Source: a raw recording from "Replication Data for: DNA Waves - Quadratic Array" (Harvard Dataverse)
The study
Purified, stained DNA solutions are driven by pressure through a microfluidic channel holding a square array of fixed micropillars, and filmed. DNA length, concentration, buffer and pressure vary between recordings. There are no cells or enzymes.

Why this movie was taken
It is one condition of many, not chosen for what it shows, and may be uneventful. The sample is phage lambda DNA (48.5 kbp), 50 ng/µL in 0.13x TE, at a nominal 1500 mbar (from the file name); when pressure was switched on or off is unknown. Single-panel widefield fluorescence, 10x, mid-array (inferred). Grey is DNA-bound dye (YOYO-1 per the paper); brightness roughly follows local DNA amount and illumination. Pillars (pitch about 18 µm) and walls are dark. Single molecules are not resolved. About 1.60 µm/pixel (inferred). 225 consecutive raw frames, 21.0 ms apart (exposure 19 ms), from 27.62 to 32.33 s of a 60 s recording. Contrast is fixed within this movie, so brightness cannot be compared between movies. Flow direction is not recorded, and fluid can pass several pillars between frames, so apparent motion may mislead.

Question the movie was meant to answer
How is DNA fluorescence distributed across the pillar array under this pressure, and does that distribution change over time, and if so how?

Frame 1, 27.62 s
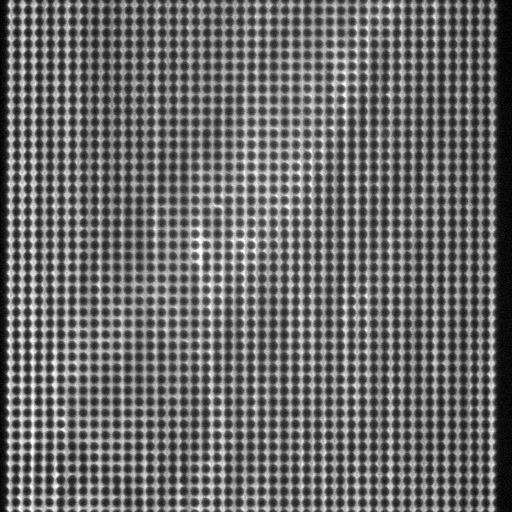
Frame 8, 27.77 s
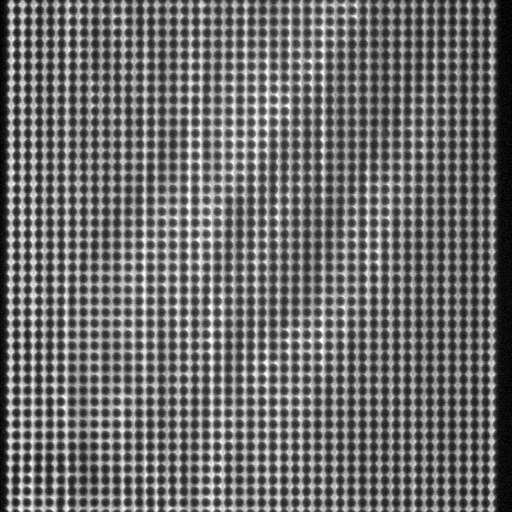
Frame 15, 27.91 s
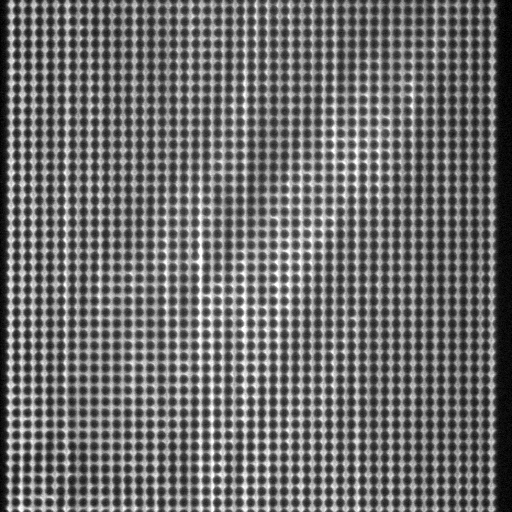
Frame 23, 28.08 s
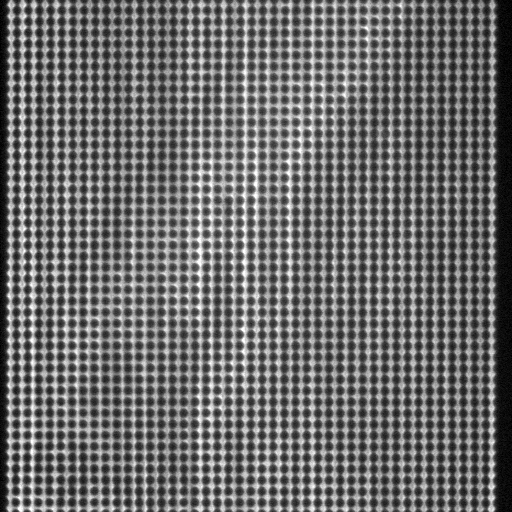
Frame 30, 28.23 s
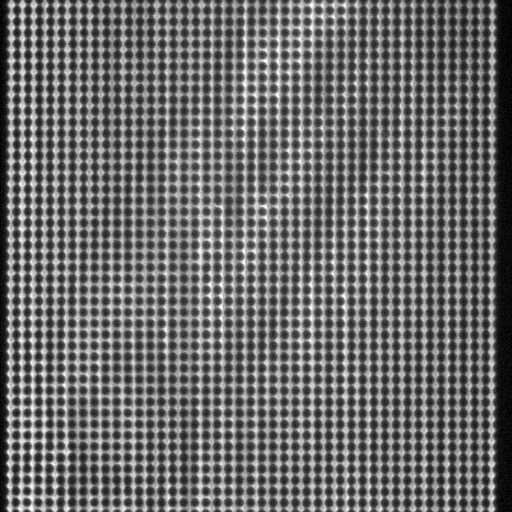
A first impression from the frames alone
All DNA-rich waves share one slant and one sideways drift in a mirror-symmetric lattice. Seen: every clear band from 27.62 to 32.33 s slants the same way and drifts toward the same side wall, and no mirror-image band or reversal appears. Established: a square array of round pillars with flow along its columns has no built-in handedness, so either orientation should be allowed. Inference: the DNA solution has either kept one of two equivalent states, each wave seeding the next through retained stress or concentration, or a small misalignment, inlet asymmetry or wall difference biases it. A memory passed from wave to wave would be the more interesting case.

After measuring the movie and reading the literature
DNA waves lean one way beside trapped debris
DNA-rich waves pushed through a regular forest of round pillars leaned the same way in all 38 wave crests counted at three pressures, but all three films show the same spot of one channel, with debris almost only on one side, so the cause of the lean was not tested and no memory between waves has been shown.

The cause of the one-way lean could not be tested: there is no restart, reversal, second position or second chip in these data. What follows is one site on one device.

When concentrated DNA is pushed through a square forest of round pillars, the solution becomes elastic and forms waves of high DNA content. The first reader saw that every wave leans and drifts the same way, and asked whether the solution remembers an arbitrary choice.

The lean is real. In the main movie 225 of 225 frames favour one orientation, with 87% of oblique power; mirroring reverses the score and an added mirror wave of half amplitude is detected. On the right side 94% of oblique moving power travels left and up, and 10 of 10 crests lean one way. Crests lie 34 degrees from the pillar columns and sweep left at 0.90 mm/s, far too slow and too strongly lagged for a readout artefact. At 2000 and 3000 mbar, 28 of 28 crests agree, with speed rising to 1.21 and 1.70 mm/s. Matching lattice, walls and a deposit show that all three films are the same place.

It is not a property of the whole array. The upper left has about nine times less oblique power and almost no handedness, and there 95 of 225 frames lean weakly the other way. The wave-bearing zone is a slanted strip. Which end is downstream is unrecorded.

What sets the hand? A tilted array is unlikely: columns follow the mean wall direction to about 0.04 degrees. The channel is not clean: 36 of 37 standing disturbances lie in the left half. I therefore prefer a fixed local or upstream bias (about 60%), inferred only. Three results count against debris as the cause: the wave edge is not pinned to the central deposit, a spot lodging at about frame 99 leaves the hand unchanged, and deposits differ between movies while the lean does not. Weak waves on the left might instead let standing patterns survive there. Memory is not excluded, but predicts the same pictures.

The source paper could not be opened. The nearest paper I opened, PMC10603618, states that round pillars give both mirrored orientations with equal probability and that triangular pillars select one. PMC10893274 mentions a diamond pattern of orientations in square arrays. The waves and their two orientations are known; left as new is one site where a nominally symmetric array shows a single hand across three pressures.

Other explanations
1. Array tilted relative to the channel. Tested: columns at 0.10 deg from image vertical, walls at 0.14 and 0.07 deg the same way, so columns follow the mean wall direction to about 0.04 deg; rows and columns orthogonal to about 0.03 deg; pitches 11.17 and 11.18 px. The 1 deg tilt suggested is excluded; a response to hundredths of a degree is not. About 5%.
2. Spontaneous choice kept by memory from wave to wave. For: no visible tilt; 38 of 38 crests of one hand; a lodging particle did not disturb it. Against: a fixed bias predicts the same; no switch was seen; one site only. About 15%.
3. The field lies within one side or one stretch of a larger two-orientation pattern. For: the wave envelope is confined and slanted; a sister paper describes a diamond pattern of orientations. Against: both walls are in view and no mirror family of comparable strength appears on the left. About 19%.
4. Optical or camera artefact. Against: bands move, speed rises with pressure, shutter lag far too small. About 1%.

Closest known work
NEAREST: PMC10603618 (Beech 2023), opened, passages read. Same: slanted DNA waves in pillar arrays with handedness as the subject; one hand dominates when triangular pillars break lateral symmetry; circular pillars give both equally. Left as new: one site with round pillars in a square lattice where one hand dominates at three pressures.
PMC10893274 (Strom 2024), opened, passages read. Same: square array of round pillars, device-scale waves, directional spatial spectrum, local flow switching left and right; in disordered arrays, regions return to the same places after pressure cycling. Differs: 400 ug/mL in 5x TE; no single-handed field in the passages read.
PMC9611613 (2022), opened, passages read. Same: elastic instabilities and a wave peak in concentrated DNA. Differs: displacement array.
PMC9709659 (2022), abstract only, not opened: symmetric-to-asymmetric flow of a micellar solution past a single cylinder; not waves.

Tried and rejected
A whole-frame structure tensor gave a uniform sign (4-18 deg) but is dominated by vertical streaks, so it was replaced by oblique Fourier power with controls. My first reading, that the waves stop at the central deposit, failed: the edge is a diagonal that passes left of the deposit at 2000 and 3000 mbar. My first left-right comparison of static deviation was about equal because column-long stripes and wall edges dominated it; removing them gives the left-sided result, and both are reported. Angular profiles around deposits depend on the chosen centre and nearby walls and are not used. Lag-1 streak correlation favours upward shifts on the right but mixes wave and fluid motion, so flow direction stays inferred. Wave-to-wave memory cannot be tested without a change of hand.

